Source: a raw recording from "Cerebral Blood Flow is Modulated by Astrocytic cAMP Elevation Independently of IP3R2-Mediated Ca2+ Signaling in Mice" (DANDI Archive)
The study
Astrocytes wrap the brain's blood vessels. The authors ask whether a rise in astrocyte cAMP changes vessel diameter, and whether calcium release through the IP3 receptor type 2 (IP3R2) is needed. bPAC, a bacterial enzyme that makes cAMP under blue light, was expressed in mouse cortical astrocytes by AAV.

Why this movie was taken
It is one of many recordings comparing IP3R2 knockout and wild-type mice; nobody chose it for what it shows, so it may be uneventful. This is an awake female IP3R2 knockout, 15 weeks old, with bPAC in astrocytes; somatosensory cortex seen from above by one-photon macroscope. Albumin-mScarlet labels plasma, so surface vessels are bright; cAMP and calcium are not shown. Left: fluorescence. Right: smoothed change from the first 14 s (mid-grey none, white brighter, black dimmer, ±5%). Bright lines along both walls mean widening, dark lines narrowing, one of each movement. Blue light: 14.2 to 15.2 s; its leak into the camera can dim all vessels then. Clip 0 to 89.4 s, 150 frames, each averaging 3 raw frames; an excerpt of a longer recording. Sideways shifts were corrected and broad brightness changes divided out; slow, even vessel brightening can come from background bleaching. Scale not recorded.

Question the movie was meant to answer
Does vessel diameter change after the blue-light pulse in a mouse lacking IP3R2, and if so when, where and in which direction?

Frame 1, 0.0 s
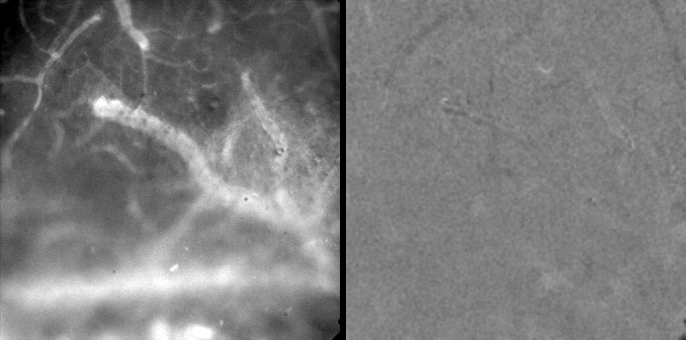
The pial vessels on the surface of this awake mouse's somatosensory cortex are filled with albumin-mScarlet in the plasma, so the signal outlines each lumen. Smooth muscle around arterioles sets their diameter, while thin-walled veins mostly follow pressure and flow. The wide trunk that gathers branches is probably a vein. The broad, blurred band is out of focus here; in a sharper recording of this mouse, arteries leave it and its two walls widen with them, so it is probably a large artery rather than the trunk's drain. The slender branching vessels in the corner beyond the trunk's blunt end may be arterioles, though shape alone cannot prove it. The blunt end itself is probably where the vessel dives into the cortex.

Beneath the surface, astrocyte endfeet wrap the penetrating vessels and the glia limitans lies under the pial ones, so astrocytes can release potassium, lipid messengers or other signals toward the muscle. Blue light will make bPAC raise astrocyte cAMP. Because IP3R2, the main route for store calcium release in astrocytes, is missing, any diameter change that follows would not need that route.

The vessels are now at rest, about 14 s before light. The change map is almost uniformly neutral, without paired lines along the walls; the faint marks near the blunt end and a neighbouring vessel tip probably reflect spontaneous tone or residual brain movement.

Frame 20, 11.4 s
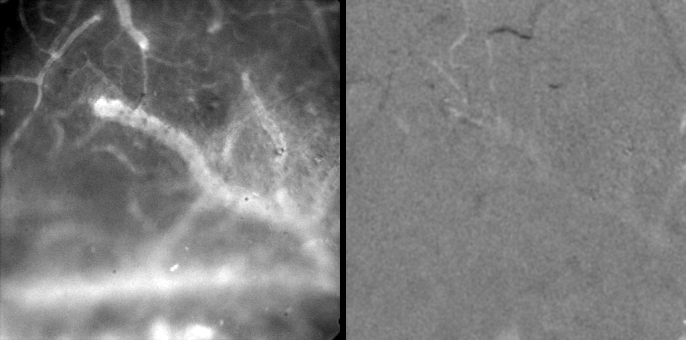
The vessels are still at rest, with no blue light given, and the arteries' tone already flickers in small pulses that reverse within a second or two. The slender branching vessel beyond the trunk's blunt end, its side branch and the limb that meets the trunk all brighten together near 5 s, and more weakly near 8.4 and 10.2 s, then dim again. At the first pulse the slender vessel's apparent width rises by only about 4%, with no clear paired wall lines, so these are at most slight shared dilations, probably spontaneous vasomotion.

A fine branch near the short, bright-tipped vessel behaves differently: it brightens faintly early on, then turns abruptly dark from about 10.2 s and is distinctly dark now. Because red cells exclude the plasma label, shifting red cell content or flow probably explains it; in so thin a vessel, a small diameter change could look the same.

The trunk's faint, patchy changes also lack paired wall lines. This baseline sets the test for the light pulse: a convincing response should be larger, sustained, paired along the walls, and should start after the light.

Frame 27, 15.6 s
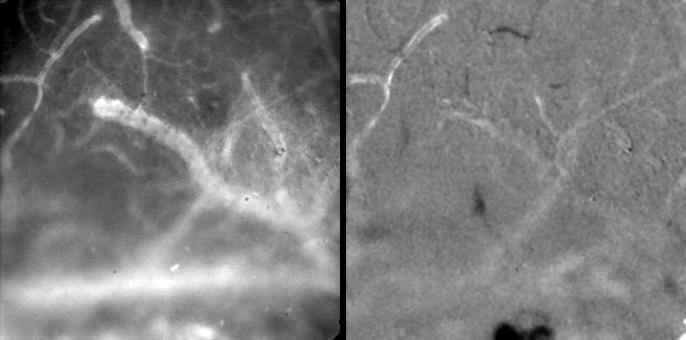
Both arteries are now dilating, but the rise began before the blue light. At 13.8 s the slender arteriole, its side branch and the limb that crosses the trunk toward the blurred band already brighten together, and the arteriole's upper stretch is about 6% wider than at rest, more than in its earlier pulses. The widening continues through the pulse and reaches about 11% by 15.6 s, with paired wall lines in the wider segment, which supports its being an arteriole. The limb brightens as one continuous line across the trunk, so it is probably a crossing artery and not a trunk tributary. The trunk itself changes only weakly and mostly on one side, as expected of a vein. A small winding vessel near its blunt end is turning darker, probably with more red cells.

Because the onset preceded the light, spontaneous vasomotion or arousal must have started the dilation. The light may have strengthened it: astrocyte cAMP could relax the muscle without IP3R2, but blue light alone can also relax arteriolar muscle in mice without any opsin [PMC5290324]. The relief-like texture at 15.0 s marks the largest brain shift so far, so startle is possible too. The dark patches below the trunk and beyond the band may reflect movement, focus or blood content.

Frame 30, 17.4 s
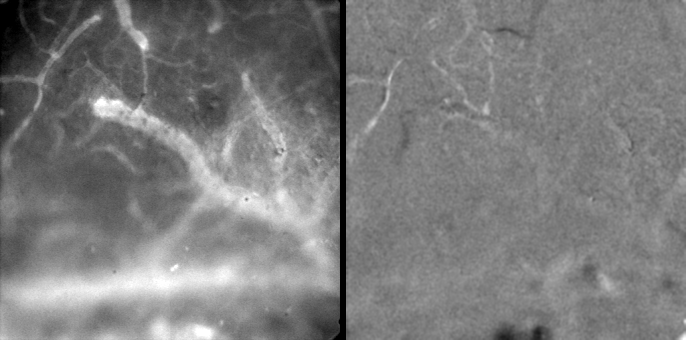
The arterial widening has been brief: it peaks about a second after the light and is already reversing. At 16.2 s the slender arteriole's upper stretch is about 14% wider than at rest, with paired wall lines, and the crossing artery is bright along its length, with a faint outline of both edges where a side branch joins near the trunk. By 17.4 s the crossing artery is back near baseline, and the arteriole stays bright mainly in its middle and lower stretches, so muscle tone is probably recovering unevenly.

Two fine vessels converging on the trunk near its blunt end brighten along single lines by 16.2 to 16.8 s and stay bright as the arteries fade. They could be venules receiving extra flow or plasma-rich blood, but they swung almost as much before the light, so the link is weak. The winding vessel near the blunt end stays dark.

Such rapid reversal is unexpected if lingering astrocyte cAMP alone held the muscle relaxed: in neurons, currents driven by bPAC's cAMP took about 10 s to halve after a brief flash [PMC8522238]. A startle or arousal response, or direct light-induced dilation, is at least as likely. A dark patch below the trunk fades over the same interval.

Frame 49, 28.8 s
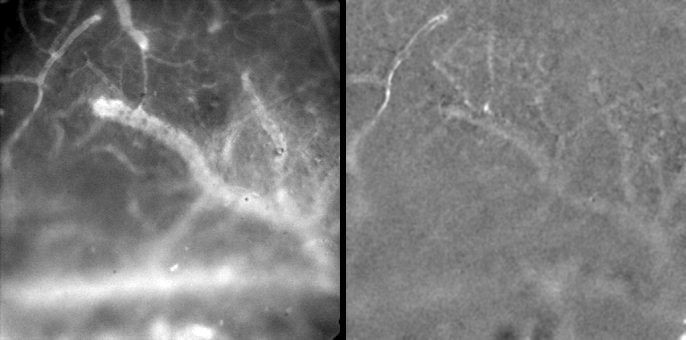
The slender arteriole has dilated again and stays wide on average, though its tone is not steady. After relaxing to baseline at 18.0 s it reopens from 19.2 s and is about 10% wider by 21.0 s. It then falls back to baseline for a moment at 23.4 s, as the crossing artery also dims, and reopens at once. By 28.8 s, more than 13 s after the light, its upper stretch is again about 10% wider, with clear paired wall lines up to its tip. The crossing artery pulses in step but from a level near rest, and is clearest near 27.0 s.

Two overlapping processes could explain this: a raised average diameter in the arteriole and a shared rhythmic drive, probably vasomotion, in both arteries. cAMP made by bPAC can outlast its light pulse, so the raised average fits an astrocyte signal that does not need IP3R2. A full return to baseline within seconds fits less well, and one trial cannot exclude spontaneous tone.

From about 21 s the trunk vein brightens diffusely, without paired wall lines, and its fine tributaries brighten as single lines. More plasma-rich inflow is possible, but slow background bleaching could produce the trunk's even rise.

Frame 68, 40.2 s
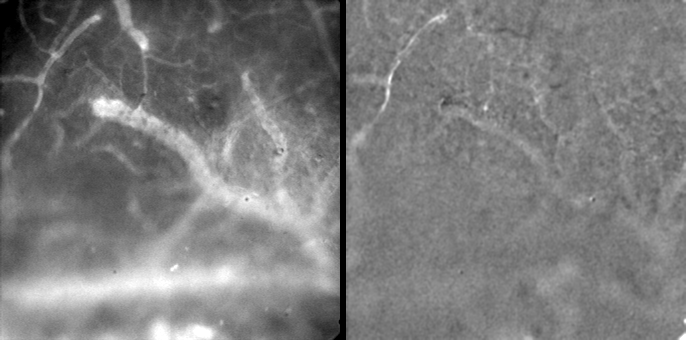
The slender arteriole stays dilated on average 25 s after the light, but its muscle tone keeps swinging. It narrows partly at 29.4 s, then at 30.6 s widens about 14% over rest, as much as just after the light, and the crossing artery widens briefly with it, both edges outlined near the trunk. The arteriole weakens again by about 32 s, including its narrower middle stretch, and strengthens to about 12% at 38.4 s. After a short dip at 39.6 s it is bright again at 40.2 s, still with paired wall lines. Peaks every 2 to 6 s on a raised average suggest vasomotion, which is common in awake cortex.

The crossing artery pulses in step but returns near baseline between pulses. Sustained relaxation in only one artery could reflect uneven bPAC expression or local tone. A small dark spot beside a bright streak below the trunk at 30.6 s looks more like shifting blood content in a small vessel than movement of the whole tissue.

The trunk vein's brightening wavers instead of climbing steadily, so bleaching alone explains it less well. The dark mark along one side of its blunt end probably reflects shifting flow or slight displacement, not narrowing.

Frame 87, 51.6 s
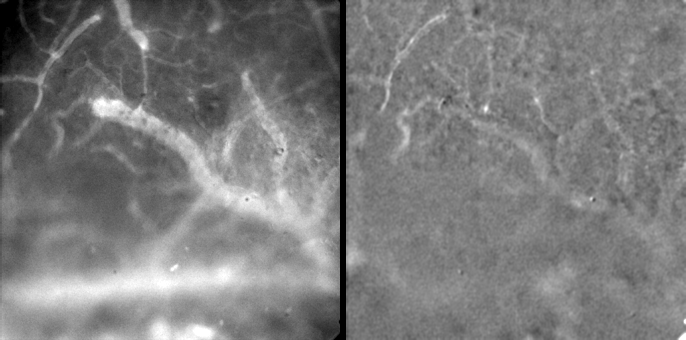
The slender arteriole held its dilation until about 47 s, then its muscle regained tone in a few seconds. Its upper stretch is still about 12% wider than at rest at 46.8 s but only about 2% at 49.2 s, when the side branch is slightly darker than at rest. It then recovers partly: at 51.6 s the upper stretch keeps weak paired wall lines, about 6% wider, while the middle stretch, side branch and lower continuation remain dimmer than at 42.0 s. A fall this quick and this uneven fits a swing in tone better than slowly declining astrocyte cAMP, although a fading signal could have made it easier.

The new event is in the small, winding vessel that appears to join the trunk near its blunt end. It flickers faintly at 42.0 s, then brightens from about 48 s and is brightest now. It brightens across its whole width, not as two wall lines, and joins what is probably a vein, so it is most likely a venule carrying more plasma and fewer red cells; slight widening is possible in so narrow a vessel.

The crossing artery shows only weak, changing brightness, with no sustained widening.

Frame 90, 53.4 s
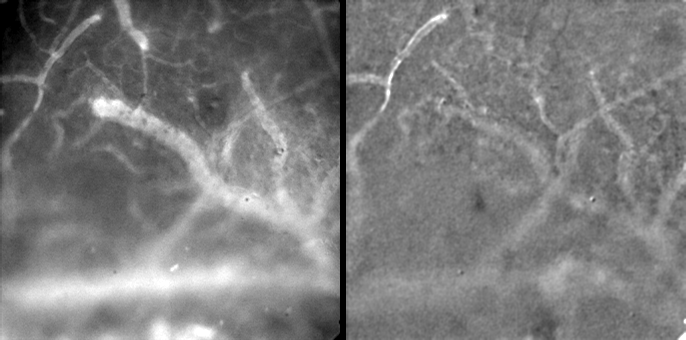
Both arteries now dilate together, 38 s after the light and with no new pulse. The slender arteriole, which had been regaining tone, widens from about 6% to about 18% over rest between 51.6 and 53.4 s, more than just after the light. Its wall lines are the sharpest yet, and its side branch and lower continuation have reopened. The crossing artery rises from a faint trace at 52.2 s to a continuous bright course across the trunk toward the blurred band, with edges outlined near the junction.

Such fast, near-simultaneous relaxation suggests a shared drive, probably arousal or body movement, rather than fading astrocyte cAMP; in other awake mice, running widens these arteries by about 20% [PMC7556878]. The dark patch below the trunk returns at 52.8 s, as it did around the light, but it may be a small vessel changing its blood content, so it does not show that the mouse moved. This event shows that these arteries can dilate strongly without light, weakening the case that the earlier responses required bPAC.

The winding venule fades as the arteries widen, consistent with changing red cell content rather than lasting dilation. The trunk vein again shows no clear paired widening.

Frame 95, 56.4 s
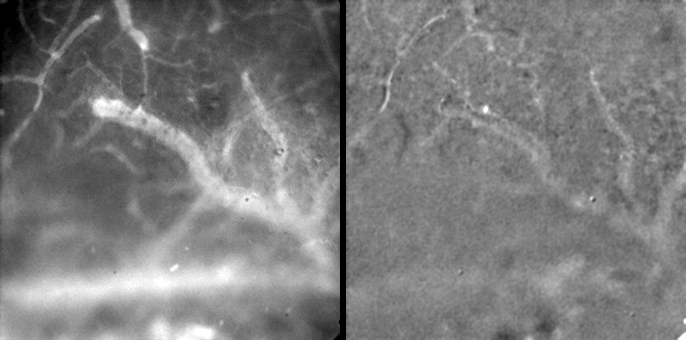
Both arteries are constricting again, so the shared dilation lasted only a few seconds. The crossing artery stays wide until about 54.6 s, fades along its whole course by 55.2 to 55.8 s and is near or slightly below baseline by 56.4 s. The slender arteriole, at its widest from 53.4 to 54.6 s, lags slightly: it is still bright at 55.2 s, then its upper wall lines thin and its side branch fades, leaving mainly the middle stretch raised.

Near-synchronous return of muscle tone again points to a shared drive switching off, probably brief arousal or movement; slowly declining astrocyte cAMP would not explain so sharp an ending. The dark patch below the trunk vanishes as the arteries relax back, which ties it to the arterial cycle without saying what it is.

The veins do not follow this fall. The trunk stays mildly bright without clear paired wall lines, and a bright spot appears where a fine tributary enters it, probably plasma-rich blood arriving. The winding venule, brightest just before this dilation, is now darker than at rest. It also darkened after the dilation around the light, so it probably fills with more red cells about 2 s after the arteries open, or narrows slightly.

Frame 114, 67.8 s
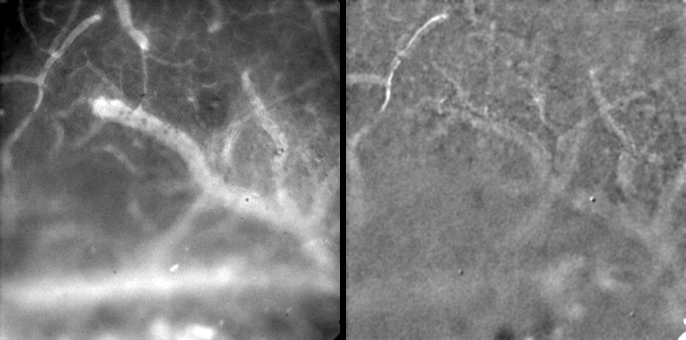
The arteries have constricted fully and then dilated together again, 52 s after the light. By 58.2 to 58.8 s both arteries are dimmer than at rest; the slender arteriole's side branch measures about 7% narrower at 58.8 s and its upper stretch about 3%. The dark line runs along one wall only, so slight narrowing is probable but part of it could be displacement. The arteriole's raised tone-free state had therefore ended by about 43 s after the pulse.

From 59.4 s the upper stretch reopens a little, by about 5%, while the middle stretch stays near baseline. The arteriole widens weakly at 65 s, pauses, then opens clearly at 67.2 s. By 67.8 s it is bright to its tip and about 13% wider, with its side branch and lower continuation recruited, while the crossing artery goes from a faint trace to a clear course across the trunk. A second shared dilation without a new pulse points to recurring spontaneous drive, probably arousal or synchronized vasomotion, and makes the response around the light harder to attribute to bPAC.

The trunk's brightening at 58.2 and 62.4 s is one-sided, with a dark opposite edge, so slight displacement is likelier than venous widening. The bright spot at its tributary comes and goes, suggesting intermittent plasma-rich inflow.

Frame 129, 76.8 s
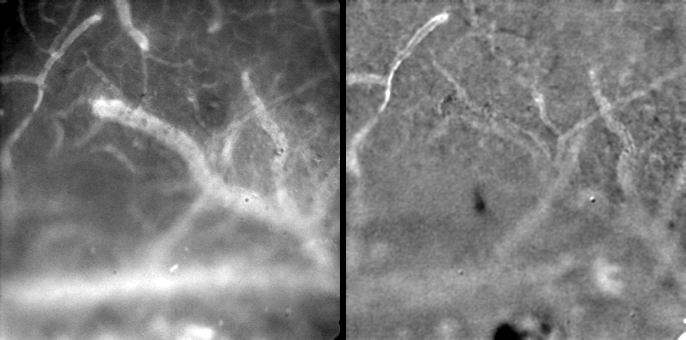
Both arteries reach the peak of one shared dilation, regain tone, and then start a third without new light. The slender arteriole is widest at 69.6 s, about 16% over rest, and the crossing artery is bright with it. The crossing artery fades by 70.8 s, both recover partly at 72.0 s, and both are near baseline by 73.2 to 73.8 s. By 76.8 s the arteriole is about 20% wider, with sharp paired wall lines and a bright lower continuation, and the crossing artery is bright along its whole course. A fine branch meeting it near the trunk rises and falls with it, so is probably arterial.

The dark patch below the trunk weakens by 73.8 s but is already strong at 75.6 s, while the arteries are only starting to widen. That order would suit movement or arousal preceding muscle relaxation, but if the patch is a small vessel it may only report its blood content; spontaneous vasomotion remains possible.

The trunk vein is brightest at 70.8 and 75.6 s, out of step with the arteries, probably through changing red cell content or slight displacement. Recurrence this long after the pulse further weakens attribution to bPAC.

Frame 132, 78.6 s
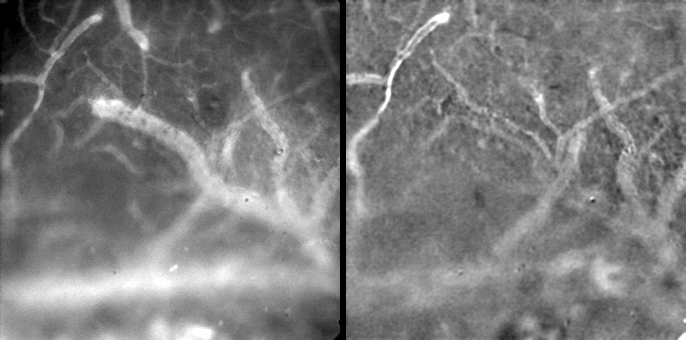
The third shared dilation is at its greatest, 63 s after the light and twice as large as the one around the pulse. The slender arteriole is about 28% wider than at rest by 78.6 s: its upper wall lines spread along its length, its side branch shows both edges, and its lower continuation brightens further down. The crossing artery also strengthens, most clearly below the trunk, where its course toward the blurred band is distinct by 78.0 to 78.6 s. The blurred band itself brightens with them, as expected if it is the larger artery feeding the crossing one.

The dark patch below the trunk has faded by 78.6 s while both arteries remain wide, so it does not simply track arterial diameter. A brief arousal or movement drive followed by slower muscle relaxation could give this slow build, though nothing here records behaviour.

Faint lines now follow both edges of the trunk's upper stretch, unevenly, and that stretch measures about 5% wider, while the trunk downstream does not widen. Its side tributaries brighten. Slight venous filling from increased arterial inflow is possible, but focus, displacement or plasma-rich blood could also contribute.

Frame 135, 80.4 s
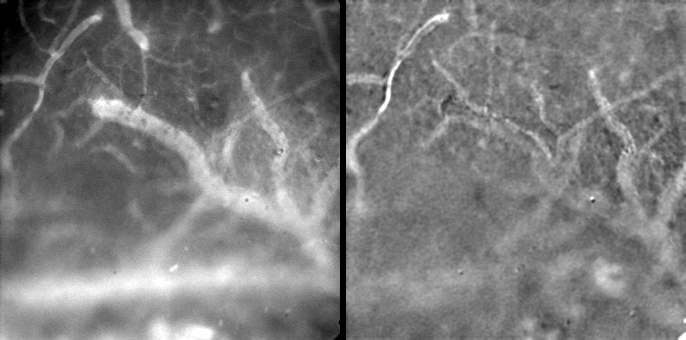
The third shared dilation has peaked and the arteries are regaining tone, the crossing artery much faster than the slender arteriole. The crossing artery dims step by step from 79.2 s, and by 80.4 s only a faint trace remains below the trunk, with a little more beside the junction. The fine branch meeting it near the trunk fades too, supporting its being arterial. In the arteriole, the upper wall lines thin and the side branch weakens, but the vessel is still about 18% wider than at rest and the narrow middle stretch stays bright. The same order appeared after the 53 s event, so muscle tone or recovery speed probably differs between these arteries.

The veins do not follow the fall. The tributary vein keeps its brightening, and uneven lines persist along the trunk's edges, whose upper stretch stays about 5% wider. Slow venous filling that outlasts the arterial inflow would fit, but the dark mark at the blunt end suggests displacement contributes.

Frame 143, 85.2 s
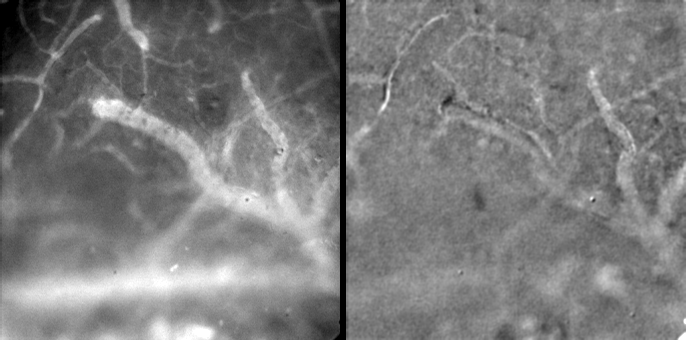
The dip in tone near 81 s was only a pause: both arteries dilate together once more, then constrict quickly, about 70 s after the light. The slender arteriole widens again from about 14% over rest at 81.0 s to about 22% by 82.2 to 83.4 s, with its wall lines, side branch and lower continuation bright, and the crossing artery is distinct on both sides of the trunk at 82.8 to 83.4 s. By 85.2 s the crossing artery is nearly at baseline, and the arteriole is about 7% wider, brightest in its narrow middle and lower stretches, so their muscle regains most of its tone within about 2 s.

The dark patch below the trunk deepens with this widening but remains at 84.6 to 85.2 s as the arteries constrict, so it is a poor guide to their drive. Renewed arousal still fits, as does vasomotion.

The trunk's upper stretch is about 6% wider than at rest, but one edge brightens more than the other, so slight venous distension and displacement may both contribute. The tributary vein stays bright, independent of arterial tone.

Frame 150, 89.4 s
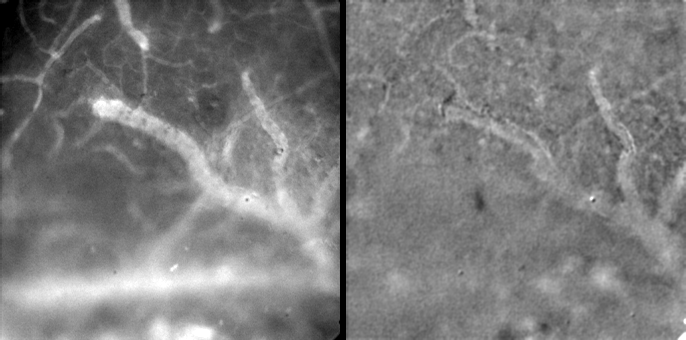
The arteries are returning to near-resting tone at the end of the clip, 74 s after the light. The slender arteriole keeps some brightness in its middle stretch until 86.4 s, is back to its resting width by 87.6 s, rebounds weakly at 88.2 to 88.8 s and is again within about 1% of rest at 89.4 s; only its lower continuation stays somewhat bright. The crossing artery shows only weak traces along the same timeline, so the shared drive is probably subsiding rather than starting another full dilation.

The dark patch below the trunk persists, and even deepens around 88.2 s, while the arteries narrow. It lies where a sharper recording of this mouse shows a small vessel, so changed blood content there, or slow focus change, is likelier than movement-linked arousal. The tributary vein and the trunk's uneven brightening also persist, independent of arterial tone.

Overall, without IP3R2 these arteries dilated around the pulse, from just before it, and the arteriole stayed wide on average, with short returns to baseline, until about 47 s. That is compatible with a cAMP contribution, but larger later dilations without light mean one trial cannot separate it from spontaneous drive.

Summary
Smooth muscle sets the diameter of pial arterioles, while thin-walled veins mostly follow pressure and flow; plasma albumin-mScarlet outlines both. Astrocytes expressing bPAC make cAMP under blue light and can signal to that muscle, here without IP3R2. Before light, both arteries showed small, shared, reversible pulses. At 13.8 s, just before the pulse (14.2 to 15.2 s), the slender arteriole and the artery crossing the trunk vein began to dilate; the arteriole peaked about 14% above its resting width at 16.2 s, and both were back near rest by 18 s. The arteriole then widened again from 19.2 s and stayed roughly 5 to 14% wide on average until about 47 s, with short dips, one of them fully to baseline at 23.4 s. Both arteries dilated together near 54 s (about 18%), dipped slightly below rest near 58.8 s, then dilated near 69.6 s (16%), 78.6 s (28%) and 83 s (about 21%), without new light. They were close to resting width by 89.4 s. The veins changed slowly and mostly out of step; the trunk's upper stretch ended about 5% wider.

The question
The movie answers this partly. Arterial diameter did change after light in this IP3R2 knockout, towards widening: paired wall lines show it in the slender arteriole at 15.6 to 16.2 s and again at 28.8 s, while the crossing artery widened only briefly. I saw no sustained arterial narrowing, only a brief slight dip near 58.8 s, and no prompt venous response. IP3R2 is therefore not required for these arteries to dilate. Whether the light or cAMP caused the early dilation is unresolved: it began before the light, and later unlit dilations were larger. In a second recording of this mouse, the arteries brightened from 15 s without an earlier rise, which favours some link to the pulse, but a larger unlit dilation followed there too, and a wild-type recording also dilated at this time amid equally large spontaneous swings. Blue light alone can relax arteriolar muscle in mice without any opsin [PMC5290324], and startle is possible. Repeated trials, light without bPAC, and wild-type mice are needed.

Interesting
First, the two arteries swung together throughout, from the small baseline pulses to the large late dilations. A shared arousal or movement drive, or synchronized vasomotion, is likely, and neither would need IP3R2. I am confident of the synchrony, not the cause. Recording pupil, whisking and locomotion, with trials without light, would test it.

Second, parts of the arteriole recovered more slowly than the crossing artery after the light and after the 54 and 79 s events. Because this recurred without light, intrinsic muscle properties or vessel size may matter more than uneven bPAC expression. I am moderately sure; diameter line scans alongside a bPAC expression map would separate these.

Third, a winding venule near the trunk's blunt end darkened about 2 s after the arteries opened, around the light and again near 56 s, and was brightest just before the 54 s dilation. More red cells arriving after arterial inflow would explain it; slight narrowing could look the same. The tributary vein's late brightening is less certain, because fine texture nearby also changed, which suggests a slow focus change. My confidence is low to moderate; two-photon measurement of diameter, red cell content and flow would decide.

